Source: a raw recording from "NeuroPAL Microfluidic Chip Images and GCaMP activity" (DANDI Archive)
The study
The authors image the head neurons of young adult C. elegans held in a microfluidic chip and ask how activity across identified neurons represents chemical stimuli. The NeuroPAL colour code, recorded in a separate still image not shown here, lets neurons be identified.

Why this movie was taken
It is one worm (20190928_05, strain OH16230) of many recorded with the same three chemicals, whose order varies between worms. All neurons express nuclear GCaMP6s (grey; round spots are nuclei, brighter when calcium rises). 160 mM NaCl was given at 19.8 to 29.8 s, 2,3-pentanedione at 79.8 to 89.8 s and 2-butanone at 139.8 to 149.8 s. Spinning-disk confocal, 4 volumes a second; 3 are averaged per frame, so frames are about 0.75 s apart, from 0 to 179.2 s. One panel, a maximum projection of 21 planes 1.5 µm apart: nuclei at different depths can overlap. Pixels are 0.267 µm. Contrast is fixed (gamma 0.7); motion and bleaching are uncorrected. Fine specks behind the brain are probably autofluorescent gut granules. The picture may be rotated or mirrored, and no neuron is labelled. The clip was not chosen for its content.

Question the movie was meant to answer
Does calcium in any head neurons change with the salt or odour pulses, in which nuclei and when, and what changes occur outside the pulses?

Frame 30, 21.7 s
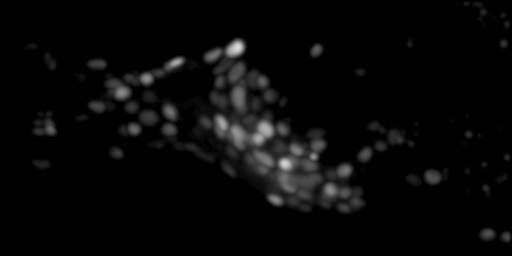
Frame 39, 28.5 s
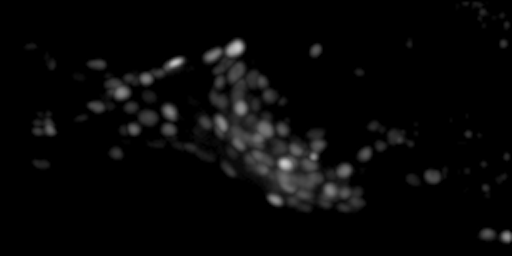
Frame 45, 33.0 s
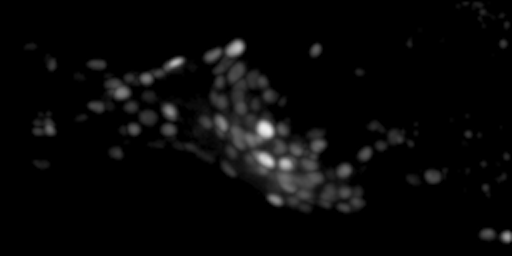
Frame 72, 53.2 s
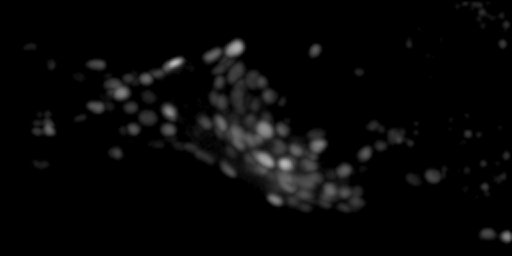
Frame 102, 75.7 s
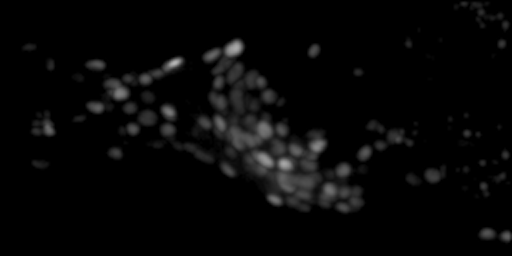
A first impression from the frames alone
One neuron is suppressed during all three chemicals but overshoots only after salt. It falls to about a third during salt and pentanedione and by about 40% around butanone. It overshoots after salt, recovers slowly after pentanedione, and stays low for over 10 s after butanone. Shared suppression with stimulus-specific release suggests convergence of several inputs. Established work has ASER and AIB falling on salt upsteps and AWC falling with odour, so an AIB-like integrator or AWC is plausible but unproven.

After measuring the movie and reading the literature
One neuron dims to salt and both odours
A nerve cell in a worm's head goes dim when salt or either of two odours arrives, much as the known odour-sensing cell AWC would; similar cells were clear in three of five other worms, one of them uncertain, and restarted quickly after salt wherever they were found.

First, what was not tested: the cell's identity, a buffer-only switch, and repeated pulses. None is possible in these movies.

The dimming is real. One elongated nucleus, bright at rest, falls about two seconds after each chemical arrives: 67% in salt, 65% in pentanedione, and in butanone 42% at its centre or 61% at its less overlapped end. It is unsaturated and the movie barely drifts. Some nearby nuclei dip more weakly, and one shares the salt pattern but rises to odours. After salt it half recovers in 0.9 s and overshoots; after pentanedione it takes 6 s, after butanone 17-19 s.

A nucleus falling clearly to all three was found in three of five other movies, weakly in a fourth, and not in the fifth. One of the three, other4, is doubtful because the network changed around its pentanedione pulse. In one worm two mirror-placed nuclei both did it. Prompt, overshooting release after salt held in all five worms with a candidate, main included. Overshoot was never confined to salt outside the main movie (0 of 4). One odour was slow to release in four of five, but not always the same odour, and other3 had none that slow.

Could processing make this? Maximum projection can stack nuclei, so a dim neighbour sets a floor and falls are lower limits; in this view left and right partners could even be merged, blurring release times. Averaging three volumes limits timing to 0.75 s. Excerpting leaves one pulse per chemical. None would create falls locked to three pulses.

AIB is a poor fit, since the cell barely moved when a reversal-like nucleus jumped more than fourfold, though an undetrended correlation with the main network component, -0.96, speaks against dismissing state altogether. ASER would not explain the odours or the mirror pair. I infer AWC at about 70%. AWC is known to be tonically active, silenced by odour and to rebound, and both AWC cells are said to respond to both odours, citing the NeuroPAL source paper. That paper could not be opened. Salt reaching AWC through ASE is an idea already in print (mentioned), untested here.

What may be new is narrow: release time, rather than depth, differs between chemicals. Order (the slow odour came first in three of four cases), side and state all compete; in other2 and other4 recovery came near network transitions. I give that reading 10%. Reading the NeuroPAL colours and repeating each pulse beside a buffer switch would decide.

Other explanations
AIB-like integrator (about 8%): AIB varies with AVA. The target ignored two large changes in a reversal-like nucleus, against AIB; but that label is inferred and the -0.96 PC1 correlation points the other way.
ASER (about 7%): fits the salt fall and overshoot. Against: equally deep odour falls; a mirror pair both falling to salt in 1 worm.
Another bilateral OFF or AWC-driven cell, such as ASK or AIA (about 10%): a check reports AIA activity correlated with AWC. Not excluded.
Artefact (about 2%) or another cell (remainder): focus or drift would not spare (284,164) or let (265,130) rise to odours. A response to valve switching or flow itself is untested, since there is no buffer-only pulse; it would not by itself predict different release times.
Network state: not the cause of the falls in main, but a live rival for other4's pentanedione fall and for the late releases in other2 and other4.
Slow odour washout: pentanedione released at 1.7 s in other6 and butanone at 2.4-2.5 s in other2 and other4, so neither is always slow to clear; slow washout in a given run is not excluded.

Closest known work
Nearest, opened in passages: PMC12324235. Same: both AWC cells respond to both of these odours. Differs: salt and release time not stated in the passages read.
PMC13690342 (opened): both AWC fall on 1-octanol and rebound on removal. Different chemical.
PMC5705214 (opened): AWC-ON tonic, inhibited by butanone, overshoot on removal, larger after longer pulses. No NaCl on AWC in the passages read.
PMC8429449 (opened): mentions AWC recruitment by ASE, citing Leinwand and Chalasani 2013, not opened.
PMC3426523 (abstract only): AWC calcium falls on odour, rises on removal.
PMC6333676 (abstract only): ASEL/ASER to AIB after salt changes.
Left as possibly new: a salt fall as deep as odour falls in an AWC-like cell, and different release times; the unopened papers may already show the first.

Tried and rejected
'Overshoot only after salt' as a rule: fails in 4 of 4 other worms with a candidate. A fixed release time for each odour: fails across worms. A simple ON/OFF-side account: both sides slow after pentanedione in other2. 'Neighbours do not share the falls': too strong, replaced by the listed values. Sliding-template null: usable in main and other2, contaminated in other4, other5, other6. PC1 correlation (-0.96, -0.97 in main; -0.28 to -0.93 in other2; -0.79 other4; -0.74 other6): not detrended, left unresolved and counted against. other5 (218,139): falls to salt only and varies with the network, not counted. other4 (266,140): salt and butanone only. other4 (309,131) and other6 (312,142): slow or network-like.

